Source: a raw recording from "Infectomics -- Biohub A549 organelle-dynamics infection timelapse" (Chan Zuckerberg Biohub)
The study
Live A549 human lung adenocarcinoma cells carrying fluorescent reporters are filmed by combined label-free and light-sheet microscopy, to follow organelles and cell state over time with or without virus. With this marker there are 45 fields with dengue virus (MOI 5, five wells) and 9 uninfected control fields (one well).

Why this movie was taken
It is one dengue field, from well B2, in a systematic collection; it was not chosen for what it shows and may be uneventful. Left panel: fluorescence, green = G3BP1 (a cytosolic protein that gathers in stress granules), magenta = pAL40 (viral infection reporter). From general knowledge, not the record, such flavivirus sensors are anchored in the endoplasmic reticulum and move into the nucleus once the viral protease cuts them. Right panel: label-free phase of the same field, one plane. 67 frames, 30 min apart, from 5 h to 38 h after infection (taking the archive's hours post perturbation as the first frame); 0.227 µm per pixel. Fluorescence is a projection that may not span the cells' whole depth, shown with gamma 0.7 and fixed contrast; the brightest parts can saturate. Bleaching, drift and focus are not corrected.

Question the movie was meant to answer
Do the distributions of G3BP1 and the infection reporter, and the cells' appearance, change during dengue exposure, and if so when and in which cells?

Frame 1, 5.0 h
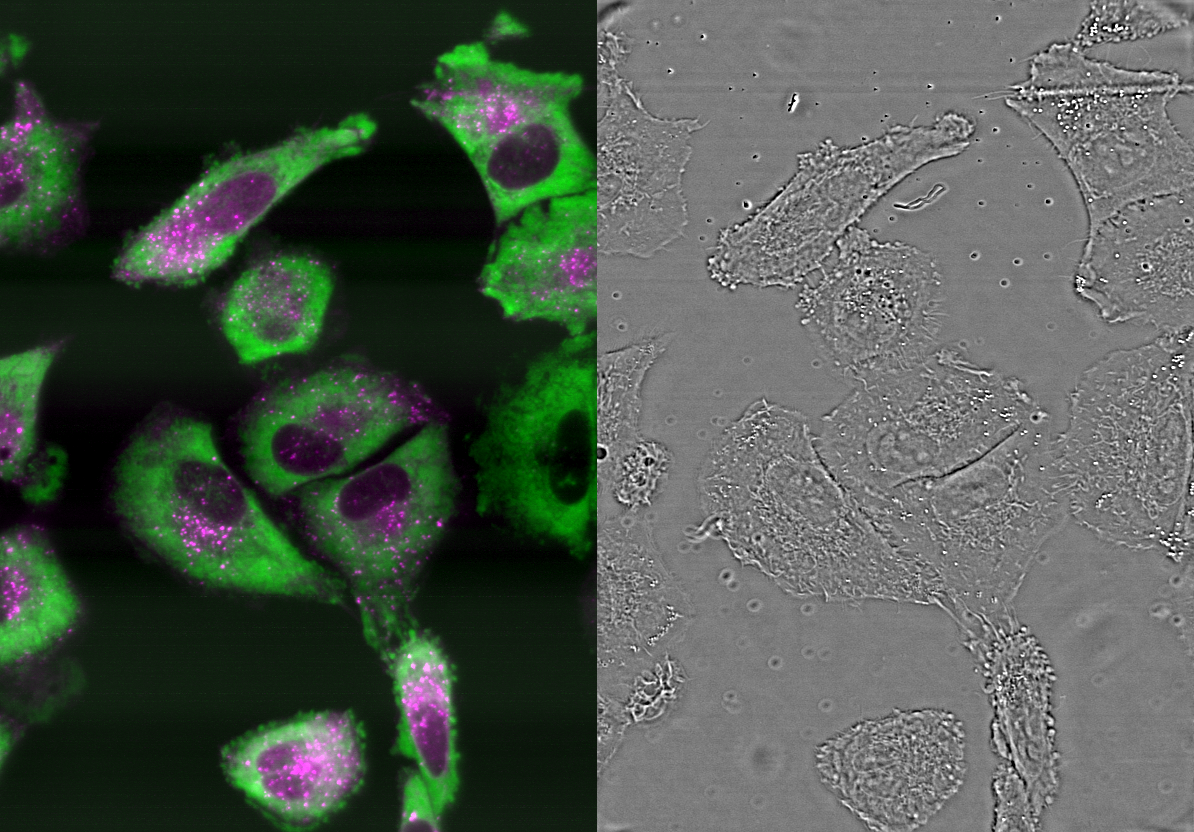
These A549 lung epithelial cells are at an early stage of dengue exposure and show no sign yet of a stress response. G3BP1 is an RNA-binding protein that normally stays dissolved in the cytosol. When translation initiation stalls and untranslated mRNA accumulates, it condenses with that RNA into stress granules. Here it fills the cytoplasm smoothly and is excluded from the nuclei, with no granules resolved, so any sensing of viral RNA has not produced visible condensation.

Dengue translates its genome at the ER as one polyprotein, which its NS2B-NS3 protease helps cut. A sensor of the pAL40 kind should release its fluorescent part into the nucleus once that protease accumulates. At 5 h, most pAL40 signal sits in puncta clustered beside the nucleus, with only a faint nuclear haze, so there is no clear sign of cleavage. An intact ER sensor should look more like a network; the puncta are probably reporter in lysosomes or other vesicles, and should not be read as viral factories.

Reporter levels differ between cells: the large cell at the right edge has abundant G3BP1 but almost no visible pAL40, so each cell must be compared with its own start. Phase shows most cells spread and attached, with intact nuclei. The test is which cells gain nuclear pAL40, and whether G3BP1 condenses before or after, if at all.

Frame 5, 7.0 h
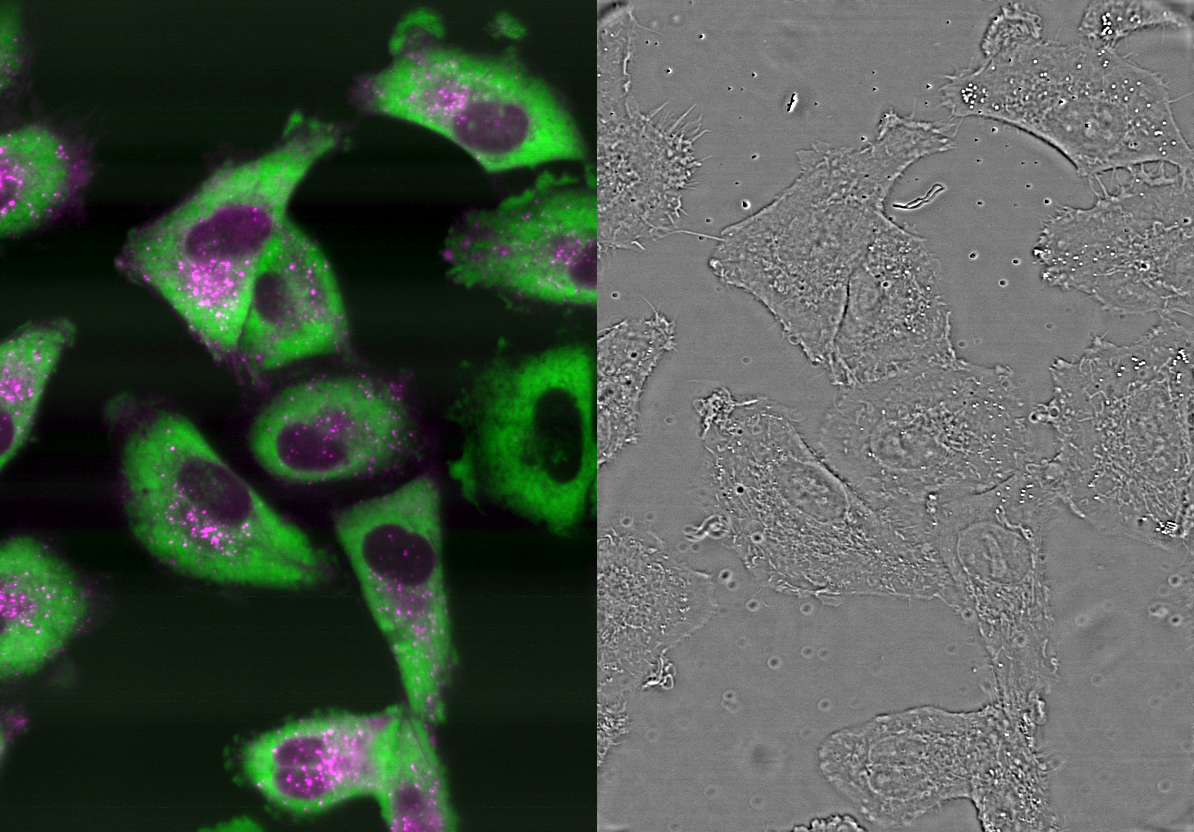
The cells spend these two hours moving and reshaping, with no visible response to virus. The elongated cell spreads into a broad triangle and presses against its compact neighbour. That neighbour flattens, so its nucleus now stands out clearly as a space without G3BP1. One member of the central trio pulls away and narrows, so its contacts with the other two are loosening. Such changes fit ordinary A549 migration, driven by actin protrusion and retraction, and need no infection to explain them.

G3BP1 stays diffuse through all of this, so neither the shape changes nor any incoming viral RNA has triggered visible granules. pAL40 puncta keep to one side of the nucleus even as cells reshape, as vesicles gathered by dynein around the microtubule-organizing centre would; those overlying nuclei are probably above or below them in the projection. Nuclear haze shows no sustained rise in any cell, so protease is probably still too scarce to detect, or these cells are uninfected.

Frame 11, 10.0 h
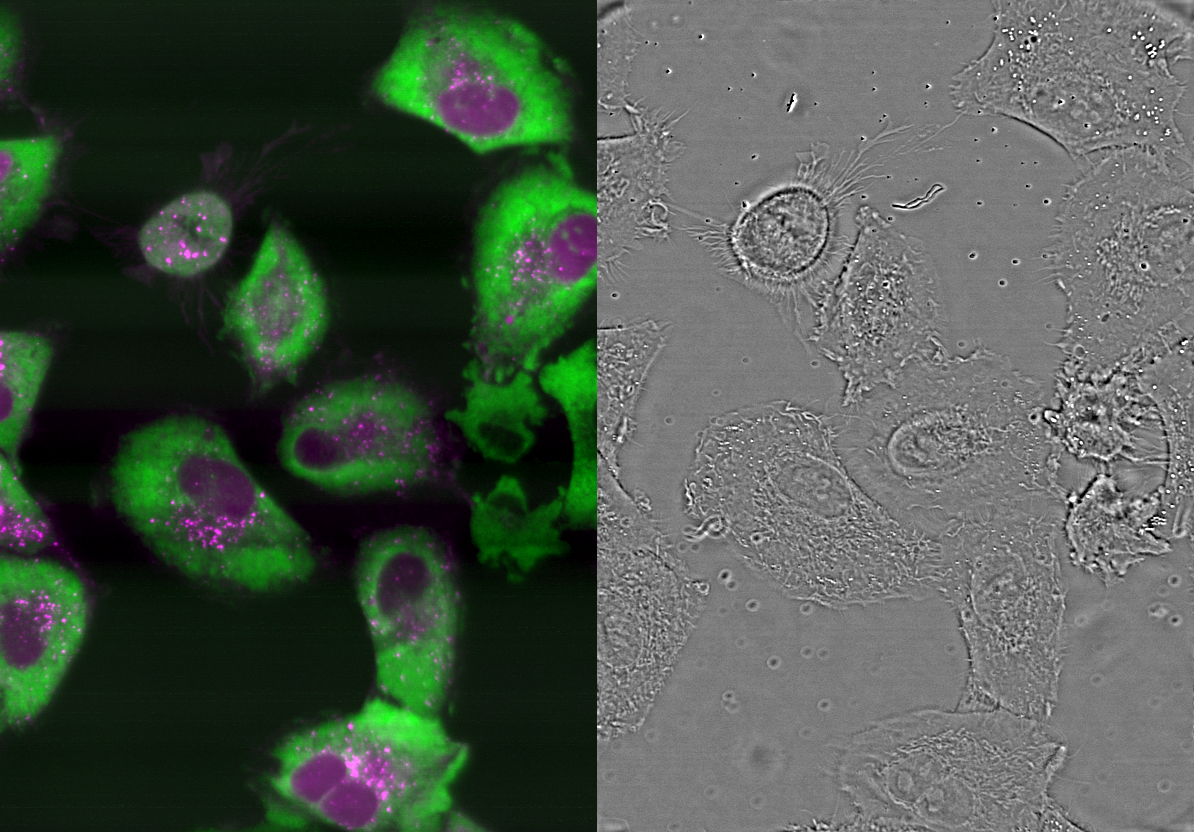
The cell cycle drives the largest changes here. The G3BP1-rich cell with little pAL40 is flat with an intact nucleus at 9.0 h, rounded at 9.5 h and two ruffled, respreading daughters at 10.0 h, so dengue exposure has not blocked its division. The triangular cell has now rounded too, leaving retraction fibres attached to the substrate. G3BP1 fills most of it except small darker central patches, as expected if its nuclear envelope has broken down around condensed chromosomes. It is probably in mitosis, but early death or detachment remains possible until it divides.

Nuclear pAL40 now looks brighter in the uppermost cell, its neighbour at the right edge and the two adjoining nuclei at the bottom, while the nuclei of the central cells stay dim. These are the first candidates for protease cleavage, though altered cell thickness or focus could contribute, so the rise must persist. G3BP1 remains diffuse in them, so any early cleavage precedes visible stress granules.

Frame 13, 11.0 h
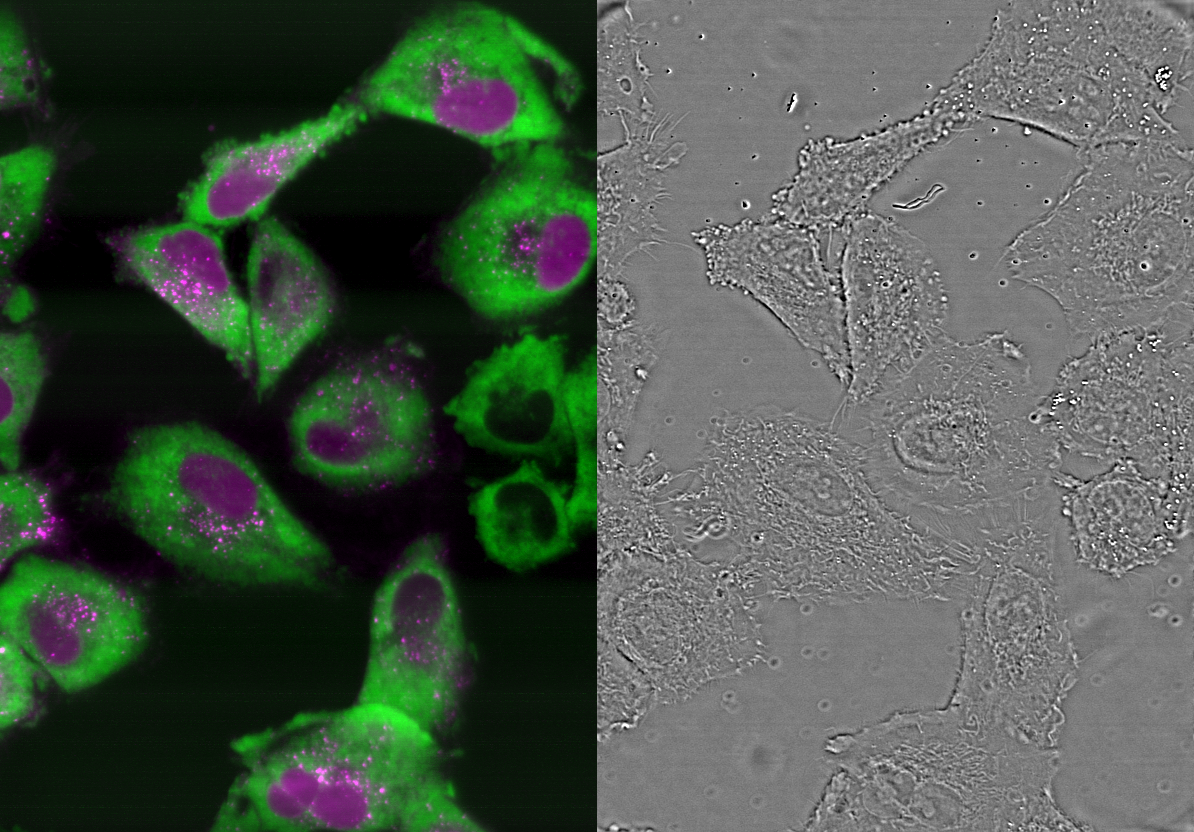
The rounded triangular cell was in mitosis, which settles the earlier doubt. By 10.5 h it has become two daughters with re-formed nuclei that exclude G3BP1. One daughter stretches toward the uppermost cell, along the side where the mother's long retraction fibres lay. These fibres keep integrin anchorage and probably guided its respreading. The other flattens against the compact neighbour.

Division also gives information about the sensor. pAL40 was spread through the mitotic cell, and both daughter nuclei now concentrate it, more strongly at 11.0 h than at 10.5 h. This fits re-import of a soluble fragment carrying a nuclear localization signal once the envelope sealed. Whether viral protease or background cleavage made that fragment is unclear, and the daughters' compactness could add brightness.

Nuclear pAL40 stays elevated in the earlier candidates, supporting a real rise but not proving infection. The G3BP1-rich daughters have intact nuclei but almost no pAL40, so the sensor could miss infection there. G3BP1 remains diffuse everywhere.

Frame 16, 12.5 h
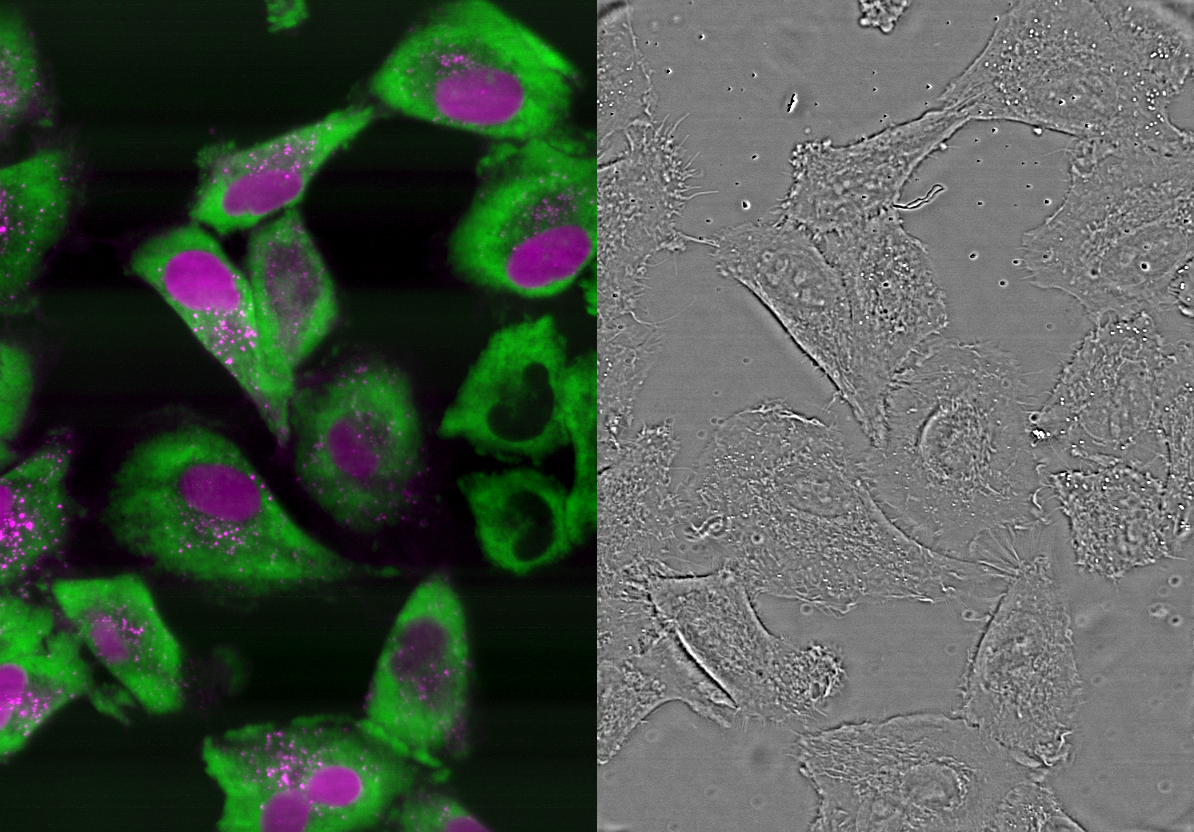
The sensor fragment keeps building up in nuclei, most clearly in the daughter beside the compact neighbour. Its nuclear pAL40 climbs at each time point and is now the strongest in view, while the cell lengthens and flattens. That weakens compactness as the explanation and points to continued import of cleaved reporter, well beyond envelope closure. Its sister, nearer the uppermost cell, gains much less, although both came from one cytoplasm. Unequal inheritance of reporter or viral replication sites could explain this, as could nuclear depth in the projection. The nuclei of the uppermost and right-edge cells keep brightening, and the two remaining central cells, still dim at 10 h, now rise as well, whereas the compact neighbour and the cell near the bottom stay dim. Sensor accumulation is therefore spreading through the field but starts at a different time in each cell, as uneven protease onset would produce; background cleavage is not excluded.

The lower-left cell narrows abruptly between 12.0 and 12.5 h as its contact with the neighbour beside it opens, leaving a thin ruffled margin ahead. Actomyosin contraction during migration is the likely cause. G3BP1 still shows no granules, even where nuclear pAL40 is strongest.

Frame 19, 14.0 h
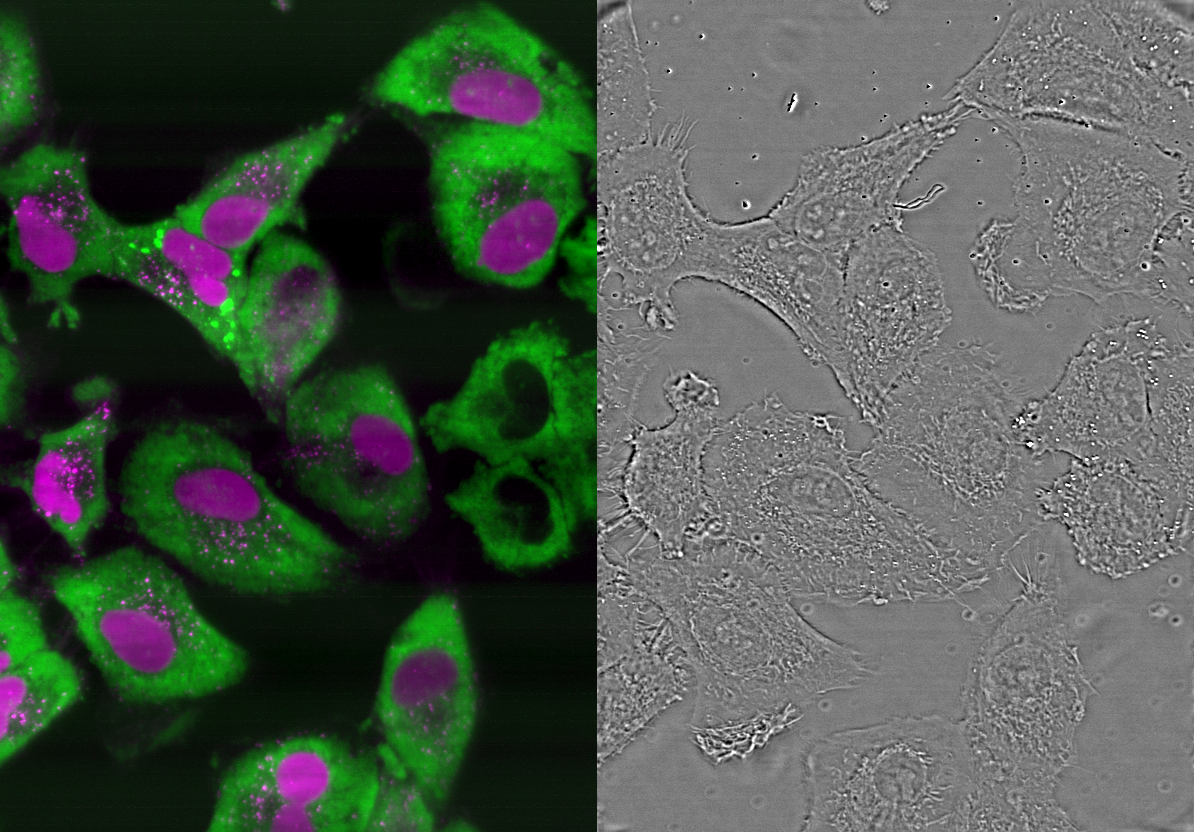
The first visible stress response begins in one cell: the daughter beside the compact neighbour, which had the strongest nuclear pAL40. Its diffuse G3BP1 condenses into many small granules by 13.0 h. By 14.0 h it has fewer, larger ones near the nucleus and along the neighbour's border, as fusing, coarsening stress granules would. They are largely separate from the pAL40 puncta. Here nuclear sensor precedes granules, consistent with viral double-stranded RNA activating PKR, which phosphorylates eIF2α and stalls translation; the trigger itself is not seen. A medium-wide stress is unlikely, since its sister and other neighbours stay granule-free, and high G3BP1 alone does not explain it, because the G3BP1-rich pair has none. Its nucleus also becomes lobed, perhaps from cytoskeletal strain or early injury.

At the left edge, two other cells retract in turn, one at 13.0 h and one at 13.5 h, with pAL40 dispersed through the cytoplasm. By 14.0 h both have respread with pAL40-filled nuclei. Mitosis probably explains this, though no splitting is seen within view.

Nuclear pAL40 rises in the lower-left cell as it respreads, without granules, so sensor accumulation does not yet predict condensation. In other work dengue inhibits stress granules and eIF2α phosphorylation (PMC4996823), which could explain such differences.

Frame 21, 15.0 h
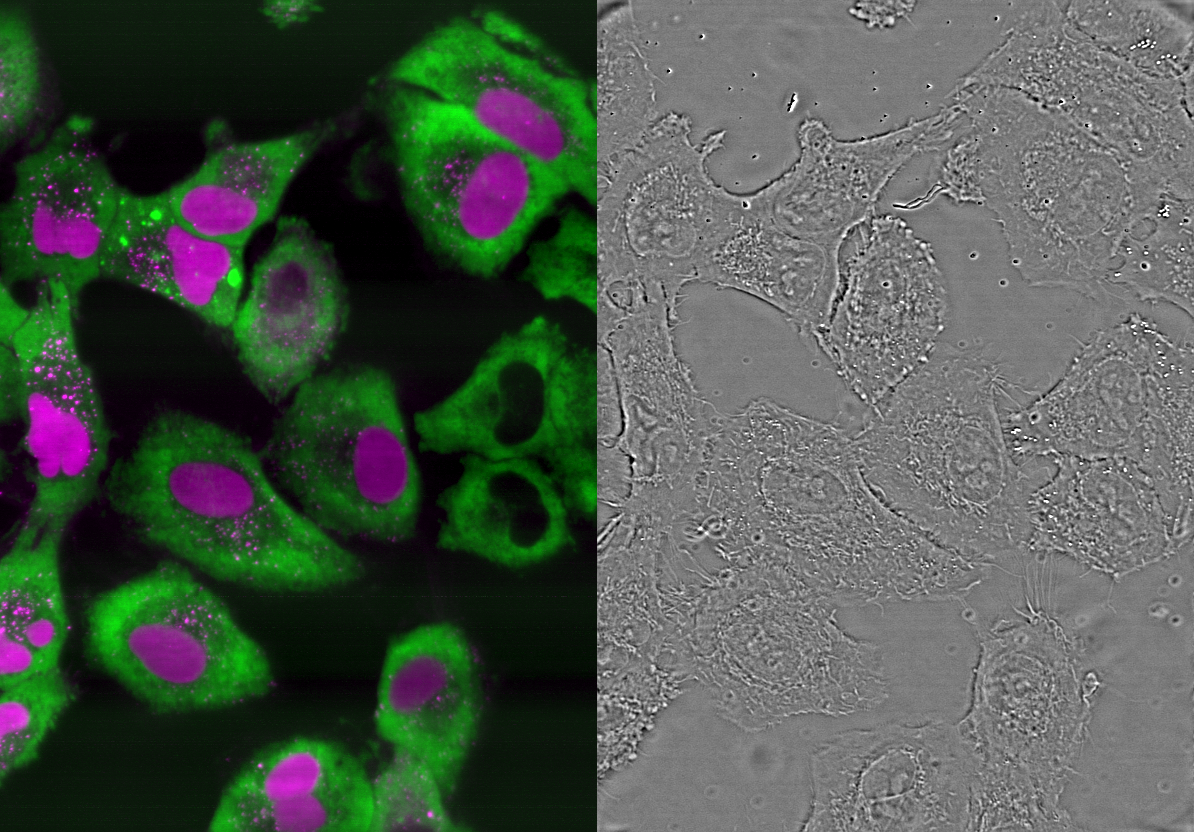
The stress granules in the affected daughter are coarsening. By 15.0 h, the many G3BP1 granules seen at 14.0 h have given way to a few larger ones, chiefly one beside the compact neighbour and others on the opposite side of the nucleus. Fusion of liquid-like condensates could produce this, but the merging itself is not resolved, and some granules may have dissolved as translation partly recovered. The daughter also withdraws its tail from along the neighbour, which contracts and partly separates; that neighbour's nucleus stays low in pAL40, so strong sensor accumulation is not needed for its shape change.

The slender cell at the left elongates to reach the cell above it, so it can still migrate despite very strong nuclear pAL40. Its nucleus is lobed, and that upper cell's nucleus becomes deeply indented too. Both cells had rounded and respread only an hour or so earlier, so an irregularly re-formed nucleus after probable mitosis could explain this; cytoskeletal force or infection-related injury are alternatives. Neither cell shows granules, so high nuclear sensor and misshapen nuclei do not by themselves predict G3BP1 condensation.

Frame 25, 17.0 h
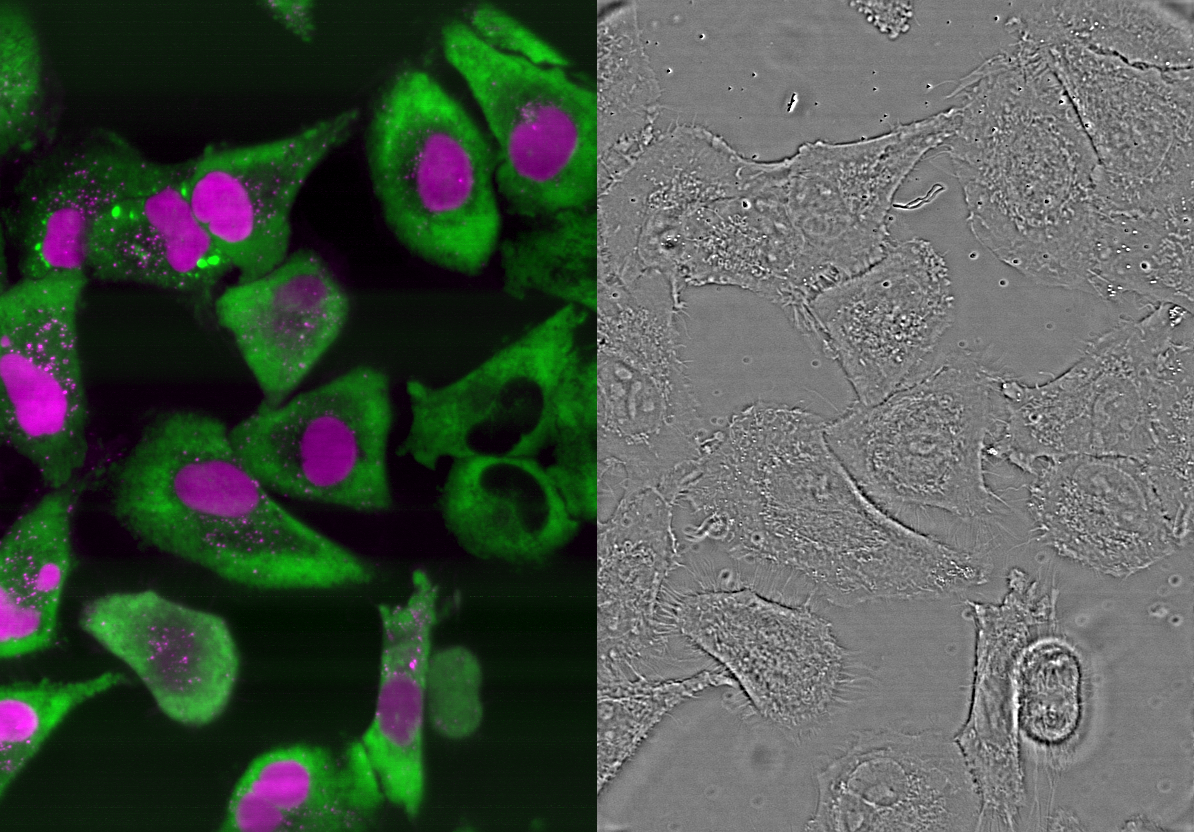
Stress granules now appear in a second cell: the one above the slender cell, whose nucleus had become indented. Its G3BP1 is still diffuse at 16.5 h, but bright granules flank the nucleus at 17.0 h, after nuclear pAL40 was already strong. This repeats the order seen in the first responder and fits a delayed, cell-by-cell translation arrest, though its brief partial rounding at 15.5–16.5 h leaves mechanical or other injury possible. The first responder keeps its granules, so its stress is sustained. Its sister's nuclear pAL40 has overtaken it, now about 40% higher, without clear granules of its own, so the amount of nuclear sensor does not set when condensation starts.

Other cells still cycle. The cell below the central pair loses its nuclear pAL40 by 17.0 h and the signal spreads through the cytoplasm, as expected when the nuclear envelope breaks down at mitotic entry. The spindle-shaped cell near the bottom has rounded into a slightly waisted capsule with two opposed phase-dense masses, probably anaphase or telophase. Moderate nuclear pAL40 therefore did not prevent mitotic entry.

